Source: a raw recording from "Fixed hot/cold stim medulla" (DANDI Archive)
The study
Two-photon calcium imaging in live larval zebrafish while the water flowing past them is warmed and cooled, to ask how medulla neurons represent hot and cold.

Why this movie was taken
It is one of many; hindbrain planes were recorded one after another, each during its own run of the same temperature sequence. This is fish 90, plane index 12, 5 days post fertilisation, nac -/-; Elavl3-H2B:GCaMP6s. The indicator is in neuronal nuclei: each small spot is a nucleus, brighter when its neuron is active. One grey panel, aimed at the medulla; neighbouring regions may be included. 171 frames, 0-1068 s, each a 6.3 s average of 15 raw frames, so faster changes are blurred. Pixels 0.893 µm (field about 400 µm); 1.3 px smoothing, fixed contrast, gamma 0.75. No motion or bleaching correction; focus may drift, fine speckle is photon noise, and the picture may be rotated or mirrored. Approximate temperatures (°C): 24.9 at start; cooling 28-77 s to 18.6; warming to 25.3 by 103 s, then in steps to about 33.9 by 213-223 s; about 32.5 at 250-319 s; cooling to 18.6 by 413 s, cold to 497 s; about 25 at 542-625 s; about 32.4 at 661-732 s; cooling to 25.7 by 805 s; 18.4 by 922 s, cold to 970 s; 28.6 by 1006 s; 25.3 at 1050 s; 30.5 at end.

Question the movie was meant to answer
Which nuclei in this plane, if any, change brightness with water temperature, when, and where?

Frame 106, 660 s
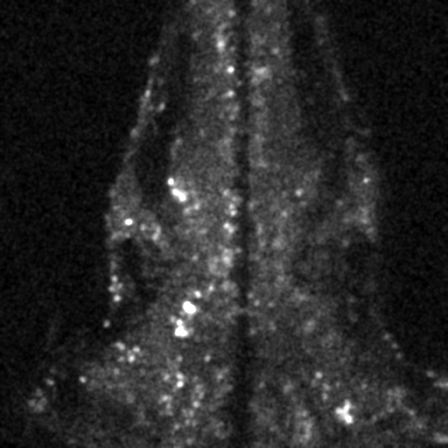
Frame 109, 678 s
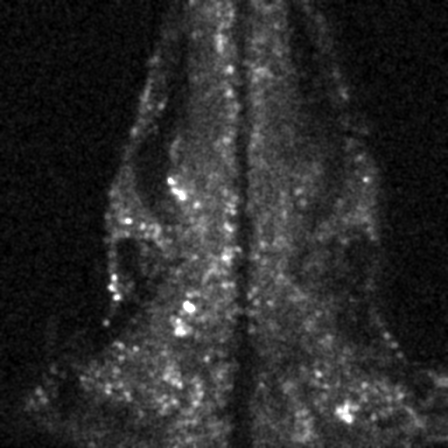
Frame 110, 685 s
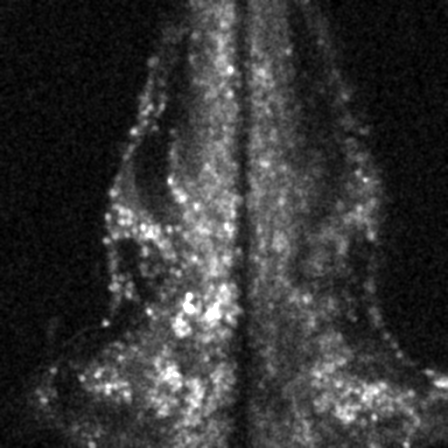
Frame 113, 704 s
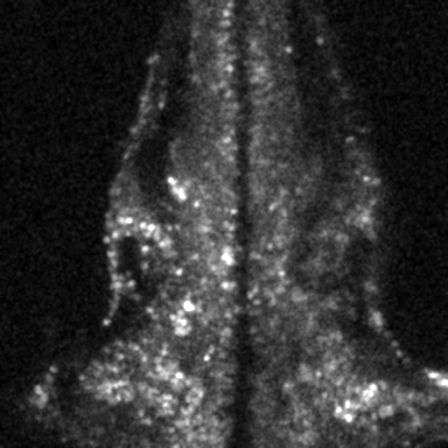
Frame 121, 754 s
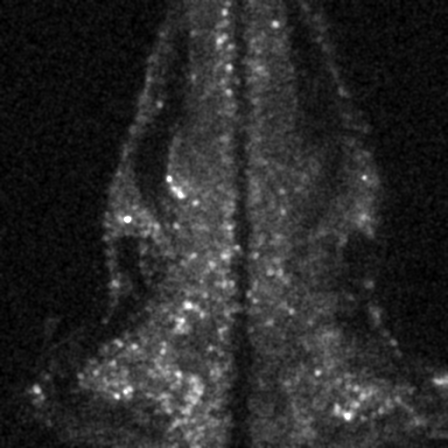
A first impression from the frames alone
One-sided local burst at the onset of the second heat surge. Seen: at 685 s a dense cluster beside the midline becomes among the brightest tissue, while the mirror position stays dim. At 697 s the lateral strips and broad-end clump look much the same, but this region is more diffuse and weaker. The mismatch favours local firing over refocusing. Established: larval zebrafish hindbrain contains lateralised populations linked to turning. Inference: accumulated heat may trigger a directed turn command. The first surge at 214 s shows no equally distinct cluster here, so it is not a fixed part of every heat response.

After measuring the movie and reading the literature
Left-right hindbrain seesaw bursts during heating
The one-sided flash of hindbrain neurons at 685 s is real, but it is the largest of seven flashes of that left-side group in this recording, all in warm water, and in two neighbouring planes of this one fish a small right-side group usually dims at the same moment, which resembles known left-right turning and gaze circuits but was not tied to any movement.

At 685 s, about 24 s after the water reached its second hot plateau, a patch of nuclei beside the midline brightens about twofold in one frame while the mirror site stays flat. Left/right ratio is 2.77, against 1.25 +/- 0.25 for the movie; 16 of 18 nuclei take part. The tissue moves under a pixel, and fine pattern elsewhere is kept. The reader's observation stands.

Its reading as a single heat-triggered event does not. This group bursts 7 times in the movie, at 289, 307, 339, 672, 685, 697 and 779 s, and a matching group bursts 6 times in plane 13, recorded in its own run. All 13 bursts fall at 28 C or above, but not at one fixed moment. Nor is the event wholly local: the long columns on both sides usually rise with it, as in a wider, perhaps swim-related, event.

What the reader missed is a partner. A small cluster just right of the midline is below its neighbouring frames in 10 of 13 left bursts, and the left group is down in 16 of 16 right bursts (adjacent bursts are counted twice). Other right regions mostly rise or hold, so a roll of the plane is unlikely. The support is uneven. I chose the right region after inspection; cross-validation passes from plane 12 to 13 (-0.37, p 0.0003) and fails from 13 to 12 (-0.11, p 0.22). The large mirror box fails in plane 12, planes 8 and 5 show nothing, and two other fish could not be matched. Antagonism also exists outside heat (-0.42, -0.21), so only the burst size is tied to warmth.

The raw processing could matter: 6.3 s averages blur faster alternation, no motion correction was applied by the movie makers (my registration is rigid and in-plane), and a fixed burst threshold favours bright, hot periods. None of these makes one cluster rise while its neighbour falls.

Alternating left and right hindbrain groups are established for turning and gaze (PMC4841782; PMC5608914), and their switching quickens with warmth (PMC10171858). I infer kinship from behaviour of the signal only; rhombomere, cell type and any link to turning are untested. The first reader's pointer to lateralised populations is plausible; the turn command and heat accumulation are unsupported. What is left as new is modest: in one fish, bursts of such a group appear in warm water, although published mean activity falls when warm. Raw frames with tail or eye recording would settle it.

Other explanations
1. Refocusing or roll of the plane (0.04). For: sides differ in look and baseline, y drift range 7.3 px, uncorrected. Against: 0.8 px shift, fine pattern elsewhere kept; right broad end and right top column rise or hold while the right paramedian cluster falls, which a roll would not give; same nuclei burst at different drift offsets.
2. Movement smear (0.05). For: frames 110-112 slightly less sharp (0.14, 0.14, 0.13; median 0.16). Against: other hot frames are as blurred, and smear does not raise one group about twofold.
3. One directed turn command from accumulated heat (0.1). Against: bursts also at 289, 339 and 779 s, and at other times in plane 13; no behaviour recorded, so untested.
4. Other lateralised motor or gaze cells, such as reticulospinal, rhombomere 4-6, inferior olive (0.4). For: both columns rise with most left bursts, as in a wide swim-related event. Not separable here.
5. One-sided sensory response to heat (0.1). For: 13 of 13 left bursts at 28 C or above. Against: timing differs between runs; the sides alternate.

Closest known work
Nearest: PMC10171858 (opened): ARTR left/right alternation at 18-33 C, switching faster when warm. Same: alternating sides, temperature dependence. Differs: steady temperatures, fast light-sheet, and mean ARTR activity falls when warm, whereas here bursts appear in warmth. Left as new: only the bursting during stepped heating, in one fish.
PMC4841782 (opened in part): turn-tuned cells in rh2-3, rh4-6 and inferior olive; no temperature.
PMC5608914 (opened in part): antiphasic hindbrain oscillator, period about 20 s; visual and gaze experiment.
PMC3674334 (opened in part): left/right hindbrain and inferior olive activity in optomotor swimming.
PMC8456632 (not opened; abstract opening): temperature changes swimming statistics.

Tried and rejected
Refocus account: rejected. Uniqueness of frame 110: rejected; a whole-plane scan finds transients of similar size at frame 165 (329,183; left) and frame 27 (297,296; right). Full mirror box as the partner: fails in plane 12. Cross-validated partner chosen in plane 13: fails in plane 12, p 0.22. Heat-specific antagonism: rejected, -0.42 and -0.21 outside heat. Planes 8 and 5: none. Cross-fish: not usable without anatomical matching. Seed map with global regression: negative right patch -0.39 and -0.30, but regression pushes values negative.

